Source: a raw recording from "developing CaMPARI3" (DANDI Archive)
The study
CaMPARI is a fluorescent calcium sensor that violet light converts permanently from green to red while calcium is high. It also dims reversibly on binding calcium, opposite in sign to GCaMP. To develop CaMPARI3, the authors expressed CaMPARI1 and candidate variants in mice with viral vectors and compared them by two-photon imaging.

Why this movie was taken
It is one of many recordings made to compare variants. Living mouse phpV10-7 (P60, sex unknown) expresses CaMPARI1 variant 10 after retro-orbital injection of a PHP.N-capsid virus. Visual cortex, about 60 µm deep by the recording's name, 950 nm, recorded during visual stimulation of unstored type and timing. Whether violet light was given in this excerpt is not stated. Left: fluorescence, darker when calcium rises. Right: the same area, fall below each pixel's 85th percentile in the clip, in noise units, white for more dimming. 150 frames, 0-59.6 s, each averaging 12 raw frames (30 Hz), smoothed in time and space. The crop is 172x172 of 512x512 px, placed with the excerpt to include the clearest local dip in the authors' traces, so not random. No motion or bleaching correction by the clip makers; noise, movement, bleaching, stray light or vessel shadows can appear. Spatial scale not recorded.

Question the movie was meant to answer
Does this variant's fluorescence change during visual stimulation, and if so where, when and how strongly?

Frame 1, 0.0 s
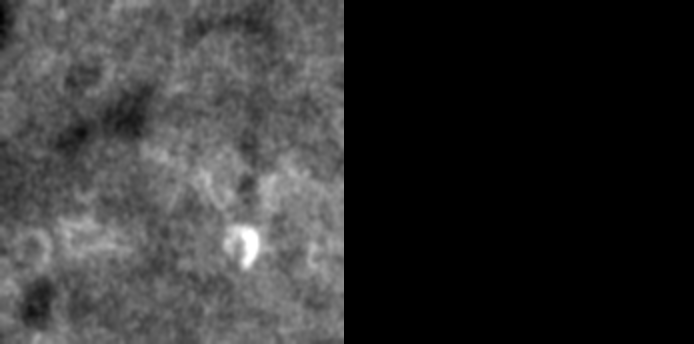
The tissue is superficial visual cortex in a living mouse, where a blood-borne virus has delivered CaMPARI1 variant 10. About 60 µm down, mouse cortex is usually layer 1: mostly dendrites and axons, with few cell bodies. The sensor probably fills this neuropil, giving the diffuse, grainy fluorescence. A few cells stand out as rings with darker centres, as expected if the sensor stays in the cytoplasm and out of the nucleus. One cell is much brighter, a crescent around a darker interior, which may reflect high expression, low calcium or some already altered sensor; one frame cannot separate these. The dark patches are probably blood vessels or unlabelled cell bodies, and their darkness alone says nothing about calcium.

When visual input makes neurons fire, calcium enters through voltage-gated channels and synaptic receptors, binds the sensor's calmodulin and dims it; as pumps clear the calcium, fluorescence should recover. The experiment asks whether variant 10 reports this, and in which cells or processes.

At this moment the dimming map is empty, so no region sits detectably below its own high-fluorescence reference. That fits calcium near its low for this clip, though bleaching would also make the earliest frames brightest. Whether a stimulus is on is unknown.

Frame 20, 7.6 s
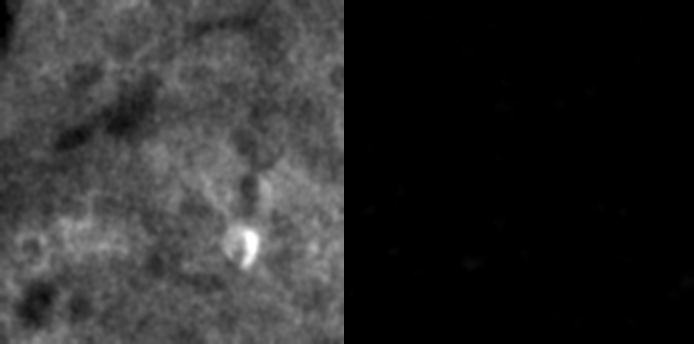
The tissue is losing fluorescence from the start: neuropil falls by about 7% in these 7.6 s, and the brightest cell and the dark, probably vascular, patches fall by about 6%. The dimming map stays empty because each point is still near or above the high level it is compared with, so emptiness here does not mean steady calcium. A loss this even, beginning with the recording, fits bleaching or light-driven switching of the sensor into a dim state; CaMPARI protocols use UV pulses to return it to its bright state before imaging (PMC6202339). A shared calcium rise or more blood above the tissue could add to it.

No local calcium response stands out. The brightest cell keeps its intense crescent and dims no more than its surroundings. Its paler side fills in, a thin process, probably a dendrite, becomes clearer, and nearby dark patches sharpen, so the tissue probably settles slightly in focus.

The few faint specks that appear at the end match no cell outline and are no larger than noise would give. Either visual drive has not reached these cells, or their calcium changes are too small to separate from this shared decline.

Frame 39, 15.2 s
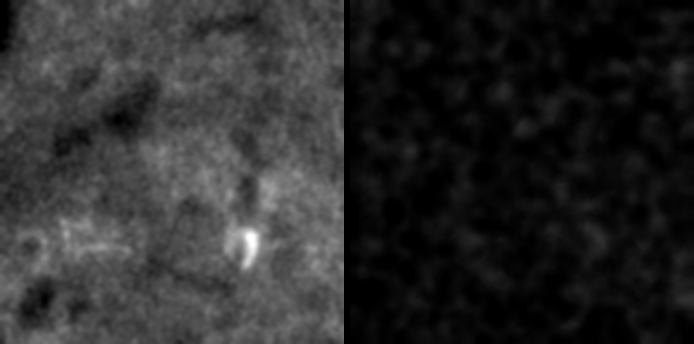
The sensor's shared loss continues more slowly, with neuropil dimming a further 4% between 7.6 and 15.2 s. The map gains faint patches at about 11 s and weak mottling from about 13 s, but this is the running decline crossing the map's threshold rather than a new event. The patches mostly shift between frames and trace no cell or dendrite.

Bleaching or switching of the sensor explains a smooth, slowing decline that also affects the dark, probably vascular, patches in proportion. If calcium contributes, visual input may be driving many fine axons and dendrites together, each too small to resolve. Dilating vessels, whose blood absorbs light, could also dim the whole area. A clear recovery would be needed to show that any part is reversible.

The brightest cell loses slightly more, about 6%, on both its crescent and its paler side, and its attached process fades, while a thin process near the ring-shaped cell looks sharper. A small focal shift could produce this, so I would not call either cell responsive.

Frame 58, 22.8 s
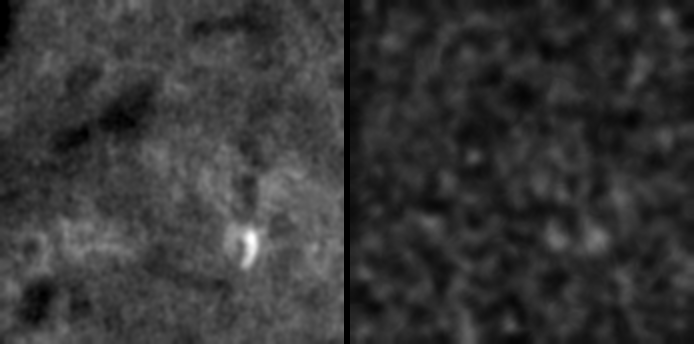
The neuropil's decline pauses and then resumes abruptly. Its fluorescence is nearly level from about 14 to 19 s, rising by less than 1%, then falls by more than 4% between 19.2 and 22.8 s. The map weakens during the pause and fills across the field by 20.4 s. So small a recovery does not exclude bleaching or sensor switching as the main cause of the earlier loss, but the new fall is faster than that trend. Calcium rising in many fine axons and dendrites would fit, as would vessel dilation or tissue movement, and without stimulus times I cannot link it to vision.

The brightest cell follows the same course more strongly: it brightens by 3 to 4% to 18.4 s, then dims by about 7% by 22.8 s on both its crescent and its paler side. Two stronger map patches emerge from 22.0 s, one on this cell and one in the neuropil beside it. They could mark local calcium entry. The cell's process, clear at 19.2 s, also fades and a dark rounded area appears beside it, so a change of focus may contribute; a response needs to persist or recur before I would credit it.

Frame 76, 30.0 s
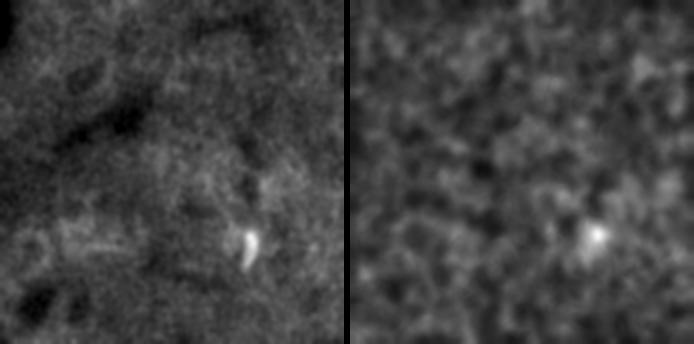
The brightest cell now shows the strongest local loss of sensor fluorescence so far, within a wider neuropil decline. The field-wide fall eases from 24.0 to 28.0 s, then resumes from 28.8 s. At the cell, the earlier map patch lingers at 24.0 s, is lost at 25.2 s and flickers back at 26.4 s before this abrupt increase. The second patch beside it is at most faint.

From about 28 to 30 s the cell's crescent and its paler side both lose roughly 7%, and its attached process nearly 6%, while neuropil loses under 3%. Calcium entering during firing and dimming variant 10 through the cytoplasm would give this even loss, with weaker entry into surrounding axons and dendrites. Blood absorbing more light above the whole area would not by itself single out one cell.

Movement is not excluded. The tissue shows almost no sideways shift, but the paler side becomes indistinct and the crescent looks narrower, as a small shift in depth could cause. A sustained loss, recovering without a focal change, would favour calcium.

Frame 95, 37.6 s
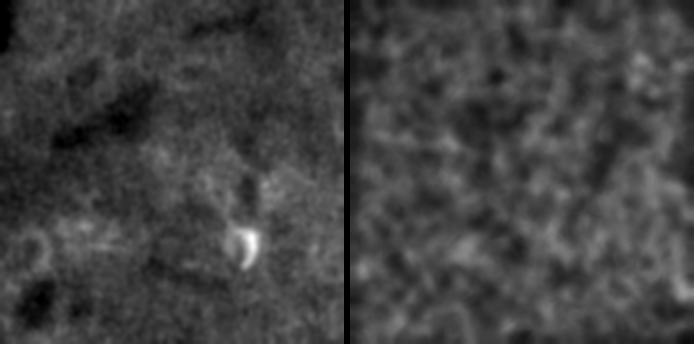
The brightest cell recovers its fluorescence over about 4 s. It stays dim to 32.4 s, brightens from 33.6 s and by 34.8 s stands about 10% above its lowest level, while neuropil regains only about 2%. Recovery excludes bleaching or permanent photoconversion as the main cause. A drop within 2 s followed by slower recovery is what calcium entry during firing, then pumping and sensor unbinding, would produce, so this is the best candidate response so far.

It does not settle the question. The cell ends slightly brighter than before the dip, its paler side refills and fine processes running from it reappear, clearest at 33.6 s, so movement back into focus could also restore signal.

The neuropil starts to dim again from about 35 s, by nearly 3% at 37.6 s. The cell dims with it, by about 4%, although it has just been so bright that little shows in the map. Cell and neuropil therefore share the timing of their swings and differ mainly in size, as expected if both follow common activity, blood flow or movement.

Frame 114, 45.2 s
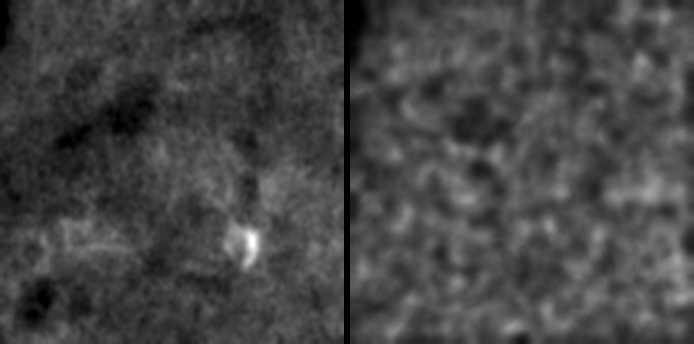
The neuropil goes through another reversible loss of fluorescence. It deepens to 40.0 s, recovers by about 3% to a bright point near 44 s, then falls again sharply by 45.2 s. These falls begin near 20, 28, 36 and 44 s, about 8 s apart. In closely related CaMPARI recordings, 4 s gratings alternated with 4 or 8 s of grey (PMC9871923), so repeated visual drive is a serious candidate.

That does not make it calcium. The dark patches, probably vessels, lose the same fraction as neuropil, though less in absolute terms, so the whole area is scaled down together. Calcium in many fine processes could do this if light from them blurs into the vessels, but so could blood: gratings also dim calcium-insensitive GFP in mouse visual cortex, mainly through blood absorption (PMC12119086).

The brightest cell dims by about 7% from 34.8 to 40.0 s, twice as much as neuropil, and fully recovers by 43.2 s before falling with neuropil at 45.2 s. A patch beside it appears at 38.8 and 41.6 s but is indistinct at 40.0 s. The ring-shaped cell loses its outline by 45.2 s, so some focal change accompanies these swings without tracking the neuropil closely.

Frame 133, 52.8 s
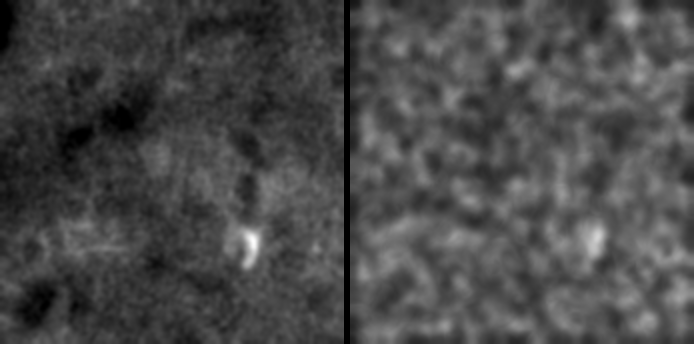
The brightest cell enters a second strong loss of sensor fluorescence, lasting longer than the one at 30 s. Its dip begins with the neuropil's fall at about 45 s, reaches about 11% below its 44 s level near 48.8 s, stays low through 51.6 s and has partly recovered by 52.8 s. Neuropil loses under 5% at most. Crescent and paler side dim by similar fractions, as cytoplasmic calcium would cause, and a plateau of several seconds could mean repeated firing keeps calcium entering as fast as pumps remove it.

Focus remains a rival: the crescent narrows, the paler side develops a dark gap, and the cell shifts sideways very slightly from about 49 s. However, the ring-shaped cell regains its outline around 47.6 s while the nearby thin process blurs, the reverse of their appearance at 30 s, so one repeated focal shift does not explain both events easily.

The neuropil dims broadly from 45 to 48.8 s, then recovers by barely 1%, on top of the slow loss present since the start. A small neuropil spot at 50.4 and 51.6 s is gone by 52.8 s, too brief to credit. Linking any of this firmly to vision still requires stimulus times.

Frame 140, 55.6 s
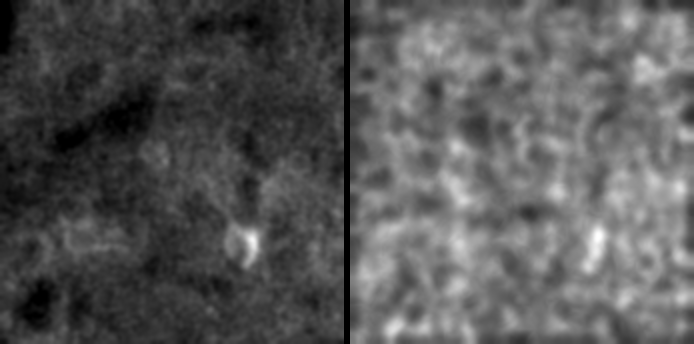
The brightest cell loses fluorescence again as the neuropil dims, but unevenly at first. The cell's earlier dip nearly clears by 53.6 s; by about 55 s the crescent has lost 6%, while the paler side has lost only about 2%, no more than neuropil. A rise in cytoplasmic calcium should dim the cell body fairly evenly. The map shows a thin streak along the crescent, flanked until about 54.8 s by a strip with little dimming, and the attached process becomes clearer. The cell lies slightly displaced sideways from its position earlier in the clip, which makes one edge of the crescent read as dimmed, so movement probably shapes this streak.

The paler side has lost about 4% by 55.6 s, so the whole cell is now dimming and a calcium contribution remains possible. The earlier dips at 30 and 48.8 s involved both sides of the cell from early on and are stronger candidates than this one.

The neuropil falls by more than 3% within 2 s, too fast for steady bleaching alone. This fall starts near 54 s, about 10 s after the previous one, so it does not fit the earlier 8 s spacing neatly. Distributed calcium, blood absorption and focal change all remain possible.

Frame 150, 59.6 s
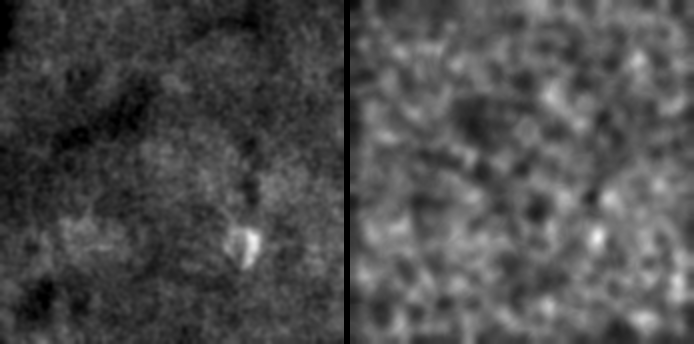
The brightest cell recovers about half of its latest loss by the end of the clip. Its dip stays strong through 56.8 s, weakens by 57.6 s and shrinks to a small spot on the crescent by 58.4 s, which persists to 59.6 s. The cell brightens by about 4%, only a little more than the neuropil's 2.5%, so much of this is the shared recovery. Falling cytoplasmic calcium could contribute. The cell's paler side is faintest during the strong dip and refills as the dip shrinks, so movement through focus is at least as likely, and the leftover spot is more probably a shifted edge than local calcium.

The neuropil ends about 20% dimmer than at the start, and the brightest cell has lost the same fraction. A matching loss in structures so different in brightness points to bleaching or slow switching of the sensor beneath the faster swings, not to a lasting calcium rise in one compartment.

Variant 10's fluorescence clearly changes. The roughly 8 s spacing of most falls makes visual drive plausible, but calcium is not established as the cause without stimulus times and a calcium-insensitive control.

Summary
Variant 10 probably fills the cytoplasm of superficial visual cortex, labelling mostly axons and dendrites plus a few cell bodies. When neurons fire, calcium enters and binds the sensor, which dims; as pumps clear calcium, it should brighten again.

The whole tissue dims from the first second: about 8% by 10 s and 20% by 59.6 s, by the same fraction in neuropil and the brightest cell. The map misses the early part because those frames lie near or above its reference level. On this decline ride reversible neuropil swings of 2 to 5%, with falls beginning near 20, 28, 36, 44 and 54 s and partial recoveries between.

The brightest cell follows these swings more strongly. It loses 7 to 8% by 30.4 s and recovers by 34.8 s, loses about 7% by 40 s, about 11% by 48.8 s with a plateau to 51.6 s, and about 8% by 56 s. The dips near 30 and 48.8 s involve both sides of the cell; the last is uneven at first and partly reflects movement.

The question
The movie answers this partly. Variant 10's fluorescence does change: by a few percent across the neuropil, and by up to about 11% in one cell. These fractions have no detector background subtracted. The swings reverse, which bleaching alone cannot explain, though the slow decline beneath them may well be bleaching or sensor switching.

The swings are probably tied to the visual stimulus, although its times were not stored. They fit an 8 s cycle counted from the recording's start, shared with two other recordings. Calcium is not established. Gratings also dim calcium-insensitive GFP in mouse visual cortex, probably through blood absorption (PMC12119086), in the same direction as this sensor. The cell's larger, mostly even dips are harder to explain that way, but small movements in depth could add to them. The clip was chosen for its dip, so it cannot show how common responses are.

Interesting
1. Neuropil dims on a cycle of about 8 to 8.5 s, by just under 1% either way when averaged at 8 s. Falls follow about 4, 12, 20, 28, 36 and 44 s, though early ones merge with the slow decline and the last comes late, near 54 s. Another recording from this mouse and one of variant 18 show an 8 s cycle with nearly the same phase; three others do not. Published CaMPARI recordings used 4 s gratings in eight directions, repeated five times, with 4 or 8 s grey gaps (PMC9871923); 4 s gaps would last 320 s, close to this recording's 321 s. I have moderate to high confidence in stimulus locking and low confidence that neuropil calcium causes it. Spontaneous vasomotion near 0.1 Hz (PMC11023696) would not be expected to share phase across recordings. Stored stimulus times and a calcium-insensitive label would test this.

2. The brightest cell dims after the expected onsets at 20, 28, 36 and 44 s by 5 to 9%, roughly twice as much as neuropil or more, but brightens slightly after the one at 52 s. It may respond to some stimuli more than others; confidence is low to moderate given its focal changes. Volumetric imaging with a structural label, and all five repeats of each direction, would show whether it is tuned.

3. The decline is fastest at the start. Two other recordings shown from their first frame also lose 4 to 5% in 10 s, whereas three excerpts taken later in their recordings show no comparable steady loss. Laser-driven bleaching or switching to a dim state fits better than calcium, with moderate confidence. CaMPARI can be returned to its bright state with UV pulses (PMC6202339); a pulse that restores the signal, or a laser-power series, would tell the two apart.

